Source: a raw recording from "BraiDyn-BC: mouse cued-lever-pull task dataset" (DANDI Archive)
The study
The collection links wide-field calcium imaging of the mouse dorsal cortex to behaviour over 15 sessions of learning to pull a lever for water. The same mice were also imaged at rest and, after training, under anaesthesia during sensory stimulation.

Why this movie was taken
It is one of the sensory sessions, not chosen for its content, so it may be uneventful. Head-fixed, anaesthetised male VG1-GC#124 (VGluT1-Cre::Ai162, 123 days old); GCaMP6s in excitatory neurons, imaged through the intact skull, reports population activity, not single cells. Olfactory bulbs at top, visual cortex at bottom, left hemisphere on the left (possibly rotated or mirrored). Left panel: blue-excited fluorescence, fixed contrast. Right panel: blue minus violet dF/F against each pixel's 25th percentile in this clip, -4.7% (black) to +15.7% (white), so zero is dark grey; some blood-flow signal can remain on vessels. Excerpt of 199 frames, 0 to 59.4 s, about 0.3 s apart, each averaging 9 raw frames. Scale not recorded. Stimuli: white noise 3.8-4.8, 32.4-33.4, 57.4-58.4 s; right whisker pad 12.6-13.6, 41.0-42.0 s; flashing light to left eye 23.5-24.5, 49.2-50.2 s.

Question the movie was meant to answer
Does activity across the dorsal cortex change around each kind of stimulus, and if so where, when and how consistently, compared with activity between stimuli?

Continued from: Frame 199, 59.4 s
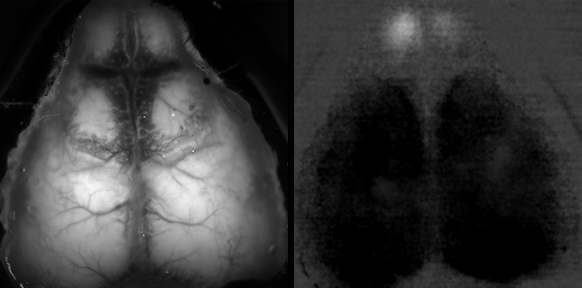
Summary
Under anaesthesia, this mouse's dorsal cortex cycled between widespread excitatory activity and silence every few seconds, resembling Up and Down states. Recurrent, callosal and thalamic connections probably spread each wave; adaptation and inhibition probably end it. GCaMP6s lags and smooths the underlying spiking.

Routes varied. The seventh wave (from 17.7 s) began in anterolateral cortex, whereas the ninth (22.8 s) and a later wave (47.4 s) began in visual cortex. Anterolateral bands could stay active while medial and posterior cortex was silent (35.7, 40.2 s). Most waves were bilateral, but single patches in one hemisphere joined weakly, lagged or were bypassed.

Noise fell on this changing background without a separable response. Right-whisker stimulation was twice followed by a bias toward the left posterolateral focus (13.2, 41.7 s). After both flashes, right lateral visual cortex rose above the left within a second, then surged at 26.1 and 51.9 s. The clip ended in near-global silence (59.4 s). The olfactory bulbs followed a slower course of their own, shared by both sides but larger on the left: up to about 9 s, down to baseline near 24 s, up again from about 38 s.

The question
Partly answered. Activity changed around every stimulus, but large changes also occurred without one. Flashes give the clearest case: the right-over-left difference in lateral visual cortex rose by about 3-5% within a second of onset, fitting crossed left-eye input, and peaked higher only after flashes. The same mouse showed both phases after both flashes of another session, so chance is a poor explanation. The strongest signal came about 1.6-1.7 s after each flash ended, so rebound is likelier than direct retinal drive. Unstimulated visual activations (10.5, 43.2 s) were less lateralised.

Whisker stimulation is suggestive: the left focus reactivated at 13.2 s while its right counterpart was silent, the clip's largest bias there, and overtook it at 41.7 s. But the focus also peaked unstimulated at 16.8 s, and the second bias was within the range seen without stimulation. Noise met three different patterns (3.9, 33.3, 57.6 s) with no auditory focus; lateral auditory cortex is poorly seen, so a response there is not excluded. In other anaesthetised mice with slow waves, sensory responses also vary with the time since the last wave (PMC9722264).

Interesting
1. The flash response has two phases. After the first flash, right lateral visual cortex surged while the rest of cortex was silent and the next wave followed, so the surge may have seeded it; it then stayed favoured for several seconds, more briefly after the second flash. A flash may leave a short-lived excitability trace that steers later waves. Confidence: moderate for the response, low for the trace. Test with many flashes to each eye, triggered at fixed wave phases, against sham trials.

2. Anterolateral cortex behaved as a separable bilateral module, leading at 17.7 s, active alone at 35.7 and 40.2 s and falling deepest at 46.8 s. The pattern is clear here; its mechanism is not. Shared thalamic or callosal drive could pair the sides. Test by silencing one side or the callosum while imaging both, with thalamic recordings.

3. The bulbs ignored the cortical cycle but rose and fell together over tens of seconds, the left swinging two to three times more. This could be breathing- or odour-related bulb activity with uneven nasal airflow. Confidence is low, because residual blood-flow signal could contribute. Test with electrodes in both bulbs, nasal airflow recording, one-sided naris block and a calcium-insensitive fluorophore control.

